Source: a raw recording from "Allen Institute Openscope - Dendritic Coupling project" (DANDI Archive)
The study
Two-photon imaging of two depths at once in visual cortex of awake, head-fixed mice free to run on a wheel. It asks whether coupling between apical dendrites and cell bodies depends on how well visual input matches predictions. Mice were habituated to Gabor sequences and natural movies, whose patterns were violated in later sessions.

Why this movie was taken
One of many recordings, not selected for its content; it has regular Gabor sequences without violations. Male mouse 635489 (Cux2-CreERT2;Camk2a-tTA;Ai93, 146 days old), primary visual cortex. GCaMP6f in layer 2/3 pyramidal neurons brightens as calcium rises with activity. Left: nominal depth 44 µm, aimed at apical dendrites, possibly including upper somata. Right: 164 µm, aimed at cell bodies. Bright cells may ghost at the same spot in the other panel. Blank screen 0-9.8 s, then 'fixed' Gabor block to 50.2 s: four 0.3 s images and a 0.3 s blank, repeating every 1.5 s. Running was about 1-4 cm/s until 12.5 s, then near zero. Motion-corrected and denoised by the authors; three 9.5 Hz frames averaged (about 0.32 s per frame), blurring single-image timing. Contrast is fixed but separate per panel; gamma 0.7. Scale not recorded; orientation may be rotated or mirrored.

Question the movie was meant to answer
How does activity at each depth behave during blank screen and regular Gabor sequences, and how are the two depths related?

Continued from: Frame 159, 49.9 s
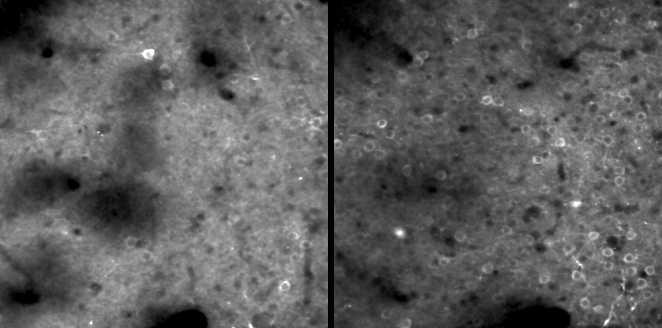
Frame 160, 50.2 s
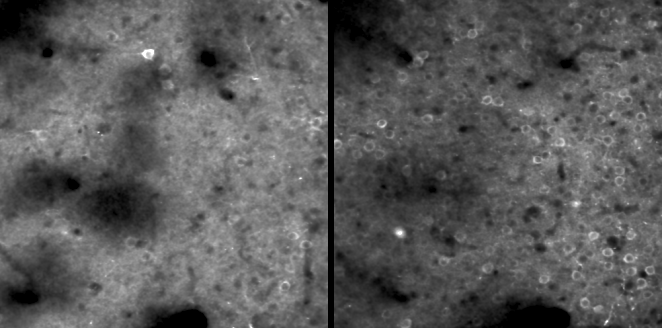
Layer 2/3 begins to clear calcium from its last cluster as the Gabor block ends. The superficial soma that had jumped up falls back to an ordinary ring with a dark nucleus within about 0.3 s, so its spiking was probably a brief burst. Over the same step, the beaded deep dendrites lose roughly a third to a half of their signal and remain faintly visible near the field edge. The compact deep site that had re-fired dims too, but keeps most of its rise.

The superficial soma and deep branches therefore decline together, but so do unrelated sites, and the soma clears faster than the branches. The branches also lit up earlier, so a shared fade adds little evidence that they belong to one neuron. Slower clearing in thin dendrites than in a soma is not what geometry alone would predict, which fits separate cells or longer-lasting dendritic input.

The superficial soma with the process remains bright, suggesting continued spiking or high residual calcium, and the compact deep cell stays unchanged. This decay resembles earlier ones within the block, and the movie reaches no further blank-screen period, so stimulus offset cannot be credited with the quieting.

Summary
Spikes or dendritic events let calcium into layer 2/3 pyramidal neurons, and GCaMP6f shows this as somata and processes that brighten quickly and fade over about a second. Most neurons stayed dim rings while firing passed between a few cells. Activity was high in the first 7 s of blank screen, fell before the Gabors began at 9.8 s, and stayed low until about 36 s without an onset surge. The background haze of unresolved processes fell with it, by roughly 15%. In the quiet period one deep soma fired repeatedly (about 11, 26.5-29.0, 32.8 and 36.9 s). At 37.2 s a surge brightened the haze in both planes within 0.3 s and recruited somata at both depths; frequent clusters followed to 50.2 s. The same four deep somata fired together at 0-0.6, 2.8 and 46.4-47.0 s, spanning blank and Gabors. Resting rings held their positions, so tissue movement does not explain these changes.

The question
The movie answers this partly. Both depths were active in the early blank, quiet through most of the Gabors and active again from 36.9 s. The haze showed no onset response and no 1.5 s rhythm, although a 3% modulation would have stood out. Averaging and the end of walking near 12.5 s leave weak tuning and state effects possible. The two planes' overall signals rose and fell almost identically (correlation 0.97), but bleed-through or out-of-focus light could contribute. Same-position pairs are most simply ghosts, and the shallow plane contains genuine somata. Some offset pairs are not ghosts: a shallow row and a compact deep site flared together at 0, 1.9 and 24 s and weakly at 48 s; two shallow segments joined a deep process at 4.7 and 38.5 s, though not at 6.6 s; and a shallow segment lit with a deep edge soma at 13.9, 31.2 and 36.0 s. These are candidates for soma–dendrite or branch–branch coupling. No process was traced between planes, so coupling is suggested but not shown, and nothing here tests whether it depends on prediction.

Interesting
1. Four widely spaced deep somata fired together three times, with the same two leading in the first and last episodes. They may form an ensemble, as known in spontaneous and evoked activity of this layer (PMC8376248). I am confident of the recurrence, less so of its cause. The full session would show how often they join, and holographic stimulation of one or two could test whether they recruit the rest.

2. The surge at 37.2 s lifted the haze almost everywhere with no walking. It may reflect arousal or recurrent drive; brief epileptiform events have been reported in one of seven mice of this genotype (PMC5604087), but this surge decayed over about a second. I am confident it is real, unsure why. Pupil tracking and local field potentials could separate these.

3. A compact deep cell stayed bright and essentially unchanged, even through the surge, although display saturation hides small changes. It may have high baseline calcium, strong expression or an indicator-filled nucleus in an unhealthy cell. Repeat imaging over days, calcium-insensitive (isosbestic) excitation and histology could separate these.

